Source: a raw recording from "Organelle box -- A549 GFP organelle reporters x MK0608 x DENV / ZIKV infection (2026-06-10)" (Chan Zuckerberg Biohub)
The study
Live A549 human lung adenocarcinoma cells carry one GFP organelle marker and one mCherry virus reporter. Wells combine MK-0608, an inhibitor of viral genome replication, or its solvent DMSO with no infection or dengue or Zika virus.

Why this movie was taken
It is one field of well 01, uninfected with 30 µM MK-0608, a drug-only control. Other movies with this marker show uninfected DMSO and Zika-infected wells with either treatment. Top left: GFP-G3BP1, a stress granule marker. Top right: label-free phase, one plane. Bottom left: mCherry pAL17, a Zika translocation sensor; from general knowledge, such sensors are anchored in the endoplasmic reticulum and move into the nucleus when cut by the viral protease. Bottom right: merge, GFP green, mCherry magenta. Four frames at 0, 6, 12 and 18 h after the first; drug timing is not stated. 0.352 µm per pixel, spinning-disk confocal. GFP is a maximum projection that may miss some cell depth. Gamma 0.7, fixed contrast; bright parts can saturate. Bleaching, drift and focus are uncorrected. Cells can move, divide or detach unseen between frames. Fields of one well may overlap and are not independent replicates.

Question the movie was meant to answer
How do the distribution and brightness of G3BP1 and the reporter, and the cells themselves, behave over 18 h with drug but no virus?

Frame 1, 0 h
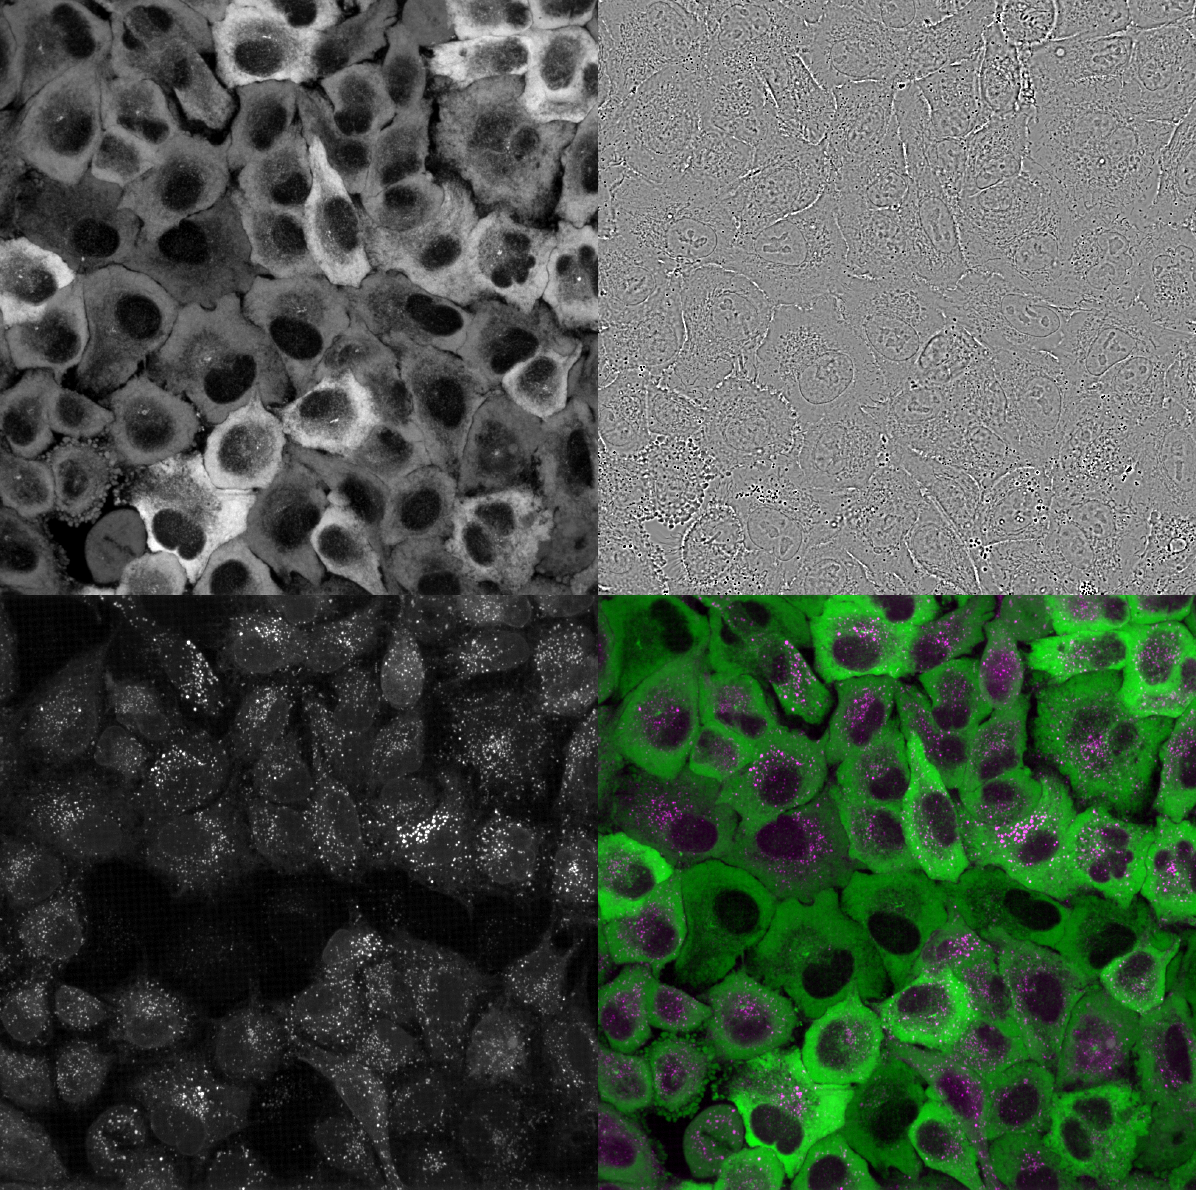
These A549 cells form a nearly continuous epithelial sheet, and the experiment asks whether a viral polymerase inhibitor alone disturbs them. G3BP1 is an RNA-binding protein that normally stays dispersed in the cytosol. In other work, when stress stalls translation and releases mRNA from ribosomes, G3BP1 condenses with that mRNA into stress granules. MK-0608 is an adenosine analogue that, once phosphorylated, blocks viral RNA synthesis; with no virus present, any response would reflect the drug, imaging or culture. The pAL17 sensor should stay out of the nucleus without viral protease.

At this first time point the cells look largely unstressed. G3BP1 fills the cytoplasm smoothly and is mostly excluded from nuclei, with only a few small bright foci in some cells, too sparse to suggest a general stress granule response. Its level varies widely between neighbours, probably through unequal transgene expression. At least one cell appears to be in mitosis: it has rounded up, and G3BP1 spreads throughout it except for a dark bar that fits a metaphase plate. A few cells have lobed or paired nuclei.

The sensor forms a faint haze with many, often perinuclear puncta, possibly lysosomes or aggregates, rather than a clean ER network. No nucleus is strongly filled, and a central group of cells expresses little sensor.

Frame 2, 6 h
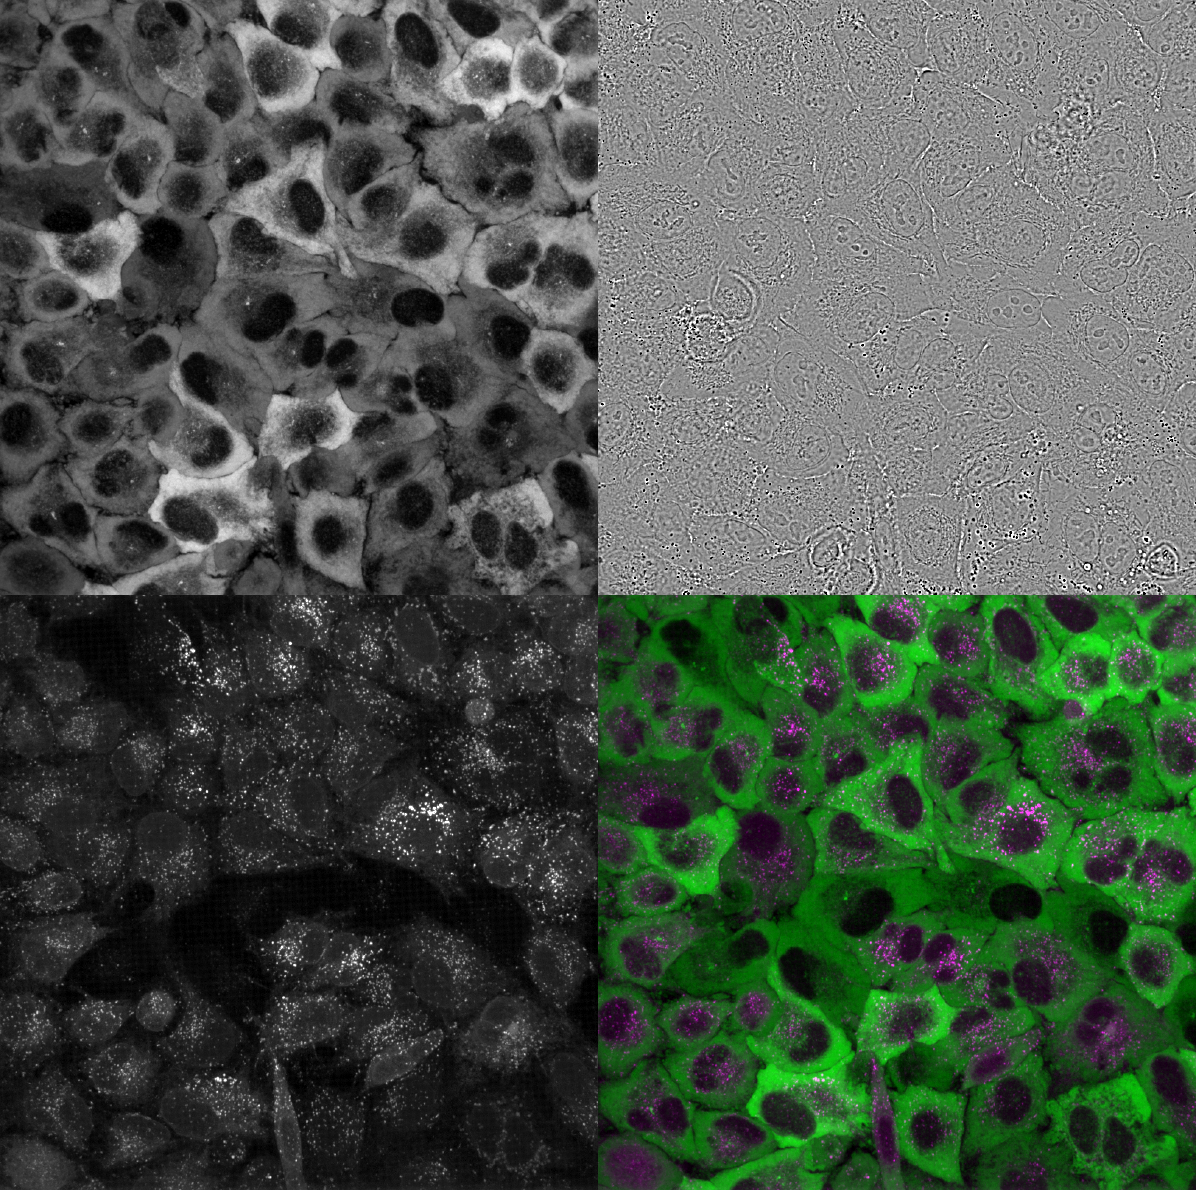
The epithelial sheet stays alive and mobile, with no sign of a general stress response after 6 h. Cells have shifted and changed shape, and neighbours now occupy most of the gap beside the earlier metaphase-like cell. That rounded cell is no longer recognizable there; it may have divided, but its daughters cannot be traced. Centrally, two small adjacent nuclei with sensor puncta clustered on their outer sides could be recent daughters or a binucleate cell.

G3BP1 remains dispersed in the cytosol and low in nuclei, with only sparse foci, so most cells are probably not assembling stress granules. A binucleate cell keeps a mottled cytoplasm, now with clearer small voids, perhaps vesicles or vacuoles that exclude G3BP1.

The sensor remains mainly punctate, but faint rims around some nuclei fit a pool in the nuclear envelope and ER. A few round or spindle-shaped cells show a more diffuse signal; without virus, this more likely reflects expression or cell thickness than cleavage. The sensor-poor group persists, although rearranged.

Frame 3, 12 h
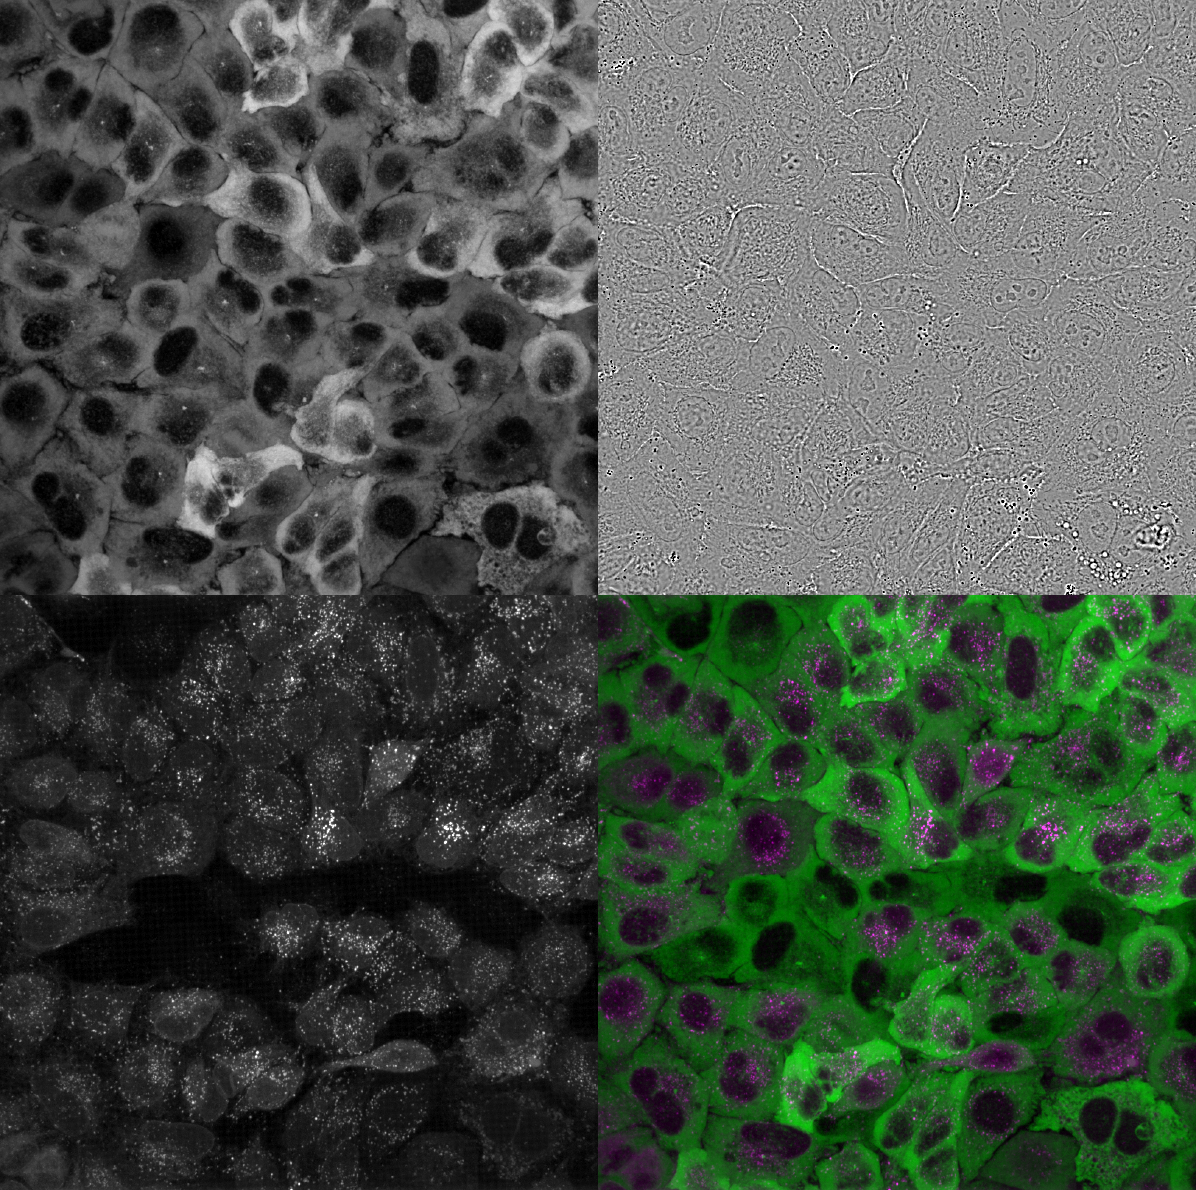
The uninfected sheet is close-packed and its cells are dividing under the drug, without a general stress granule response by 12 h. G3BP1 stays dispersed and low in nuclei, and its sparse foci do not increase. This argues against a widespread initiation block that strips mRNA of ribosomes, although translation can fall without granules (PMC7648617).

Two rounded cells lack an ordinary nucleus. In each, two parallel G3BP1-poor bars lie roughly 8–10 µm apart across a brighter midzone, as expected of chromosome sets separating in anaphase. Elsewhere, a weak G3BP1 expressor with one nucleus at 6 h has been replaced by two matched weak cells, and a strong central expressor by two strong ones; both fit completed divisions. The earlier central sensor-rich pair now occupies separate cells, favouring recent daughters if they are the same.

The mottled binucleate cell has more voids and refractile droplets, suggesting vacuolation or lipid accumulation. A G3BP1 ring overlies one nucleus beside a refractile body; it could be a cytoplasmic pocket or overlying material. One strong expressor contains several dark compartments, perhaps nuclear lobes or vacuoles.

The sensor stays mainly punctate, and its sparse expressors persist. The brightest spindle cell has a nucleus dimmer than its cytoplasm, which argues against cleavage there.

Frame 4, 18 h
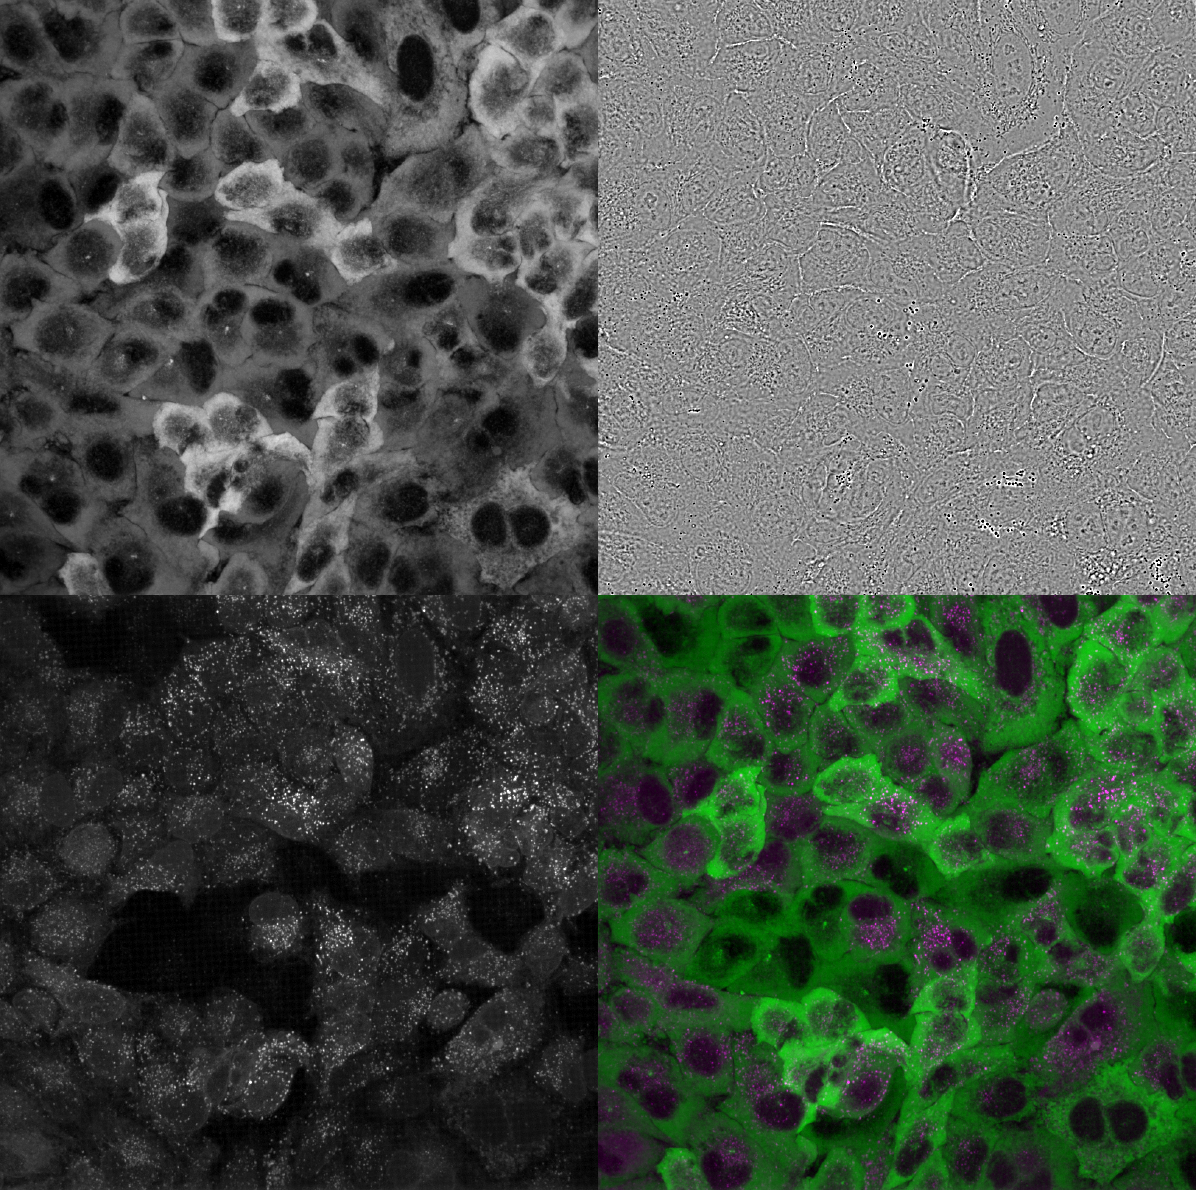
The uninfected sheet reaches 18 h under drug more crowded and still mobile, without a general stress granule response. A hand count finds about 98 cells in the field, against about 65 at 0 h, so division has probably outpaced loss, although inward migration could contribute. G3BP1 remains dispersed in the cytosol and low in nuclei, with only isolated foci.

The two anaphase-like cells of 12 h are no longer recognizable. Near each former position, two similar strong expressors now lie together, fitting their daughters. The dividing cells looked dimmer, however, so six-hour gaps leave this lineage probable rather than proven. The weak pair and the central strong pair persist.

The binucleate cell keeps both nuclei, but its cytoplasm is finer-textured, its refractile droplets are fewer and the G3BP1 ring is gone. This weakens my earlier suggestion of progressive vacuolation: the change was probably local and partly reversible, or the ring was overlying material. The strong expressor with several dark compartments persists.

The sensor stays mainly punctate and the sensor-poor group persists. The conspicuous diffuse spindle cells are no longer recognizable. One rounded cell has a moderate haze over its nucleus, perhaps from cell thickness, but no nucleus fills strongly. The drug thus causes no obvious collapse here, but subtler effects need the DMSO control.

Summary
These A549 cells form an epithelial sheet that stayed attached, kept rearranging and became more crowded over 18 h under MK-0608 without virus. G3BP1 is an mRNA-binding protein that, in other work, condenses into stress granules when translation initiation is blocked (PMC7648617). Here it remained dispersed in the cytosol and low in nuclei at 0, 6, 12 and 18 h, with only sparse foci, so most cells probably were not mounting a sustained stress granule response. The sensor remained mainly in perinuclear puncta over a faint haze and strongly filled no nucleus, as expected without viral protease.

The cells continued to divide. One was metaphase-like at 0 h, and two showed paired, anaphase-like G3BP1-poor bars at 12 h. Single weak and strong G3BP1 expressors were replaced by matched pairs between 6 and 12 h, and strong pairs lay near the former anaphase-like cells at 18 h. A central sensor-rich pair at 6 h lay in separate cells by 12 h. These lineages are probable, not tracked. A binucleate cell gained voids and refractile droplets through 12 h, then had fewer and a finer texture by 18 h.

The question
The movie answers the descriptive question largely. All four frames show diffuse cytosolic G3BP1 without widespread granules, a mainly punctate sensor and a continuous, mobile, proliferating sheet. Foci did not increase, as in two DMSO fields, whereas the same measure rose more than twofold in a Zika-infected DMSO field, where nuclei also filled with sensor. So these reporters can respond under infection. Isolated diffuse sensor cells here do not show cleavage, because shape or expression could explain them.

Mean sensor signal stayed nearly level. Mean G3BP1 signal fell by about 12%, against 15–18% in two other fields of this well and 4–6% in two DMSO fields. Bleaching, focus, crowding or well differences could explain this; with one well per condition, it is not a demonstrated drug effect. Transient granules, divisions or deaths could fall between frames.

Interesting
1. A sensor-poor group persists beside sensor-expressing neighbours, although its cells still express G3BP1. It could be a clone that lost or silenced the sensor transgene. The patch is clear; its cause is a guess. Lineage tracking, transgene PCR and sensor mRNA FISH would test this.

2. Recognizable cells rose from about 65 to 98 by hand count, a roughly 1.5-fold increase. Confidence is high for crowding and moderate for division as its main cause, given mitotic cells in two frames; inward migration may add to it. A DMSO field also became visibly more crowded. Nuclear labelling and imaging every 5–10 min in both wells would measure division and migration.

3. Binucleate cells, lobed nuclei and a strong expressor with several dark compartments recur. They could reflect failed cytokinesis, nuclear deformation, vacuoles or one cell inside another. One binucleate cell is convincing; the other interpretations are uncertain. Multinucleate or lobed cells also occur in DMSO, so their presence does not implicate the drug. DNA, lamin and membrane labels with 3D time-lapse would distinguish them, and counts in both conditions would test drug dependence.

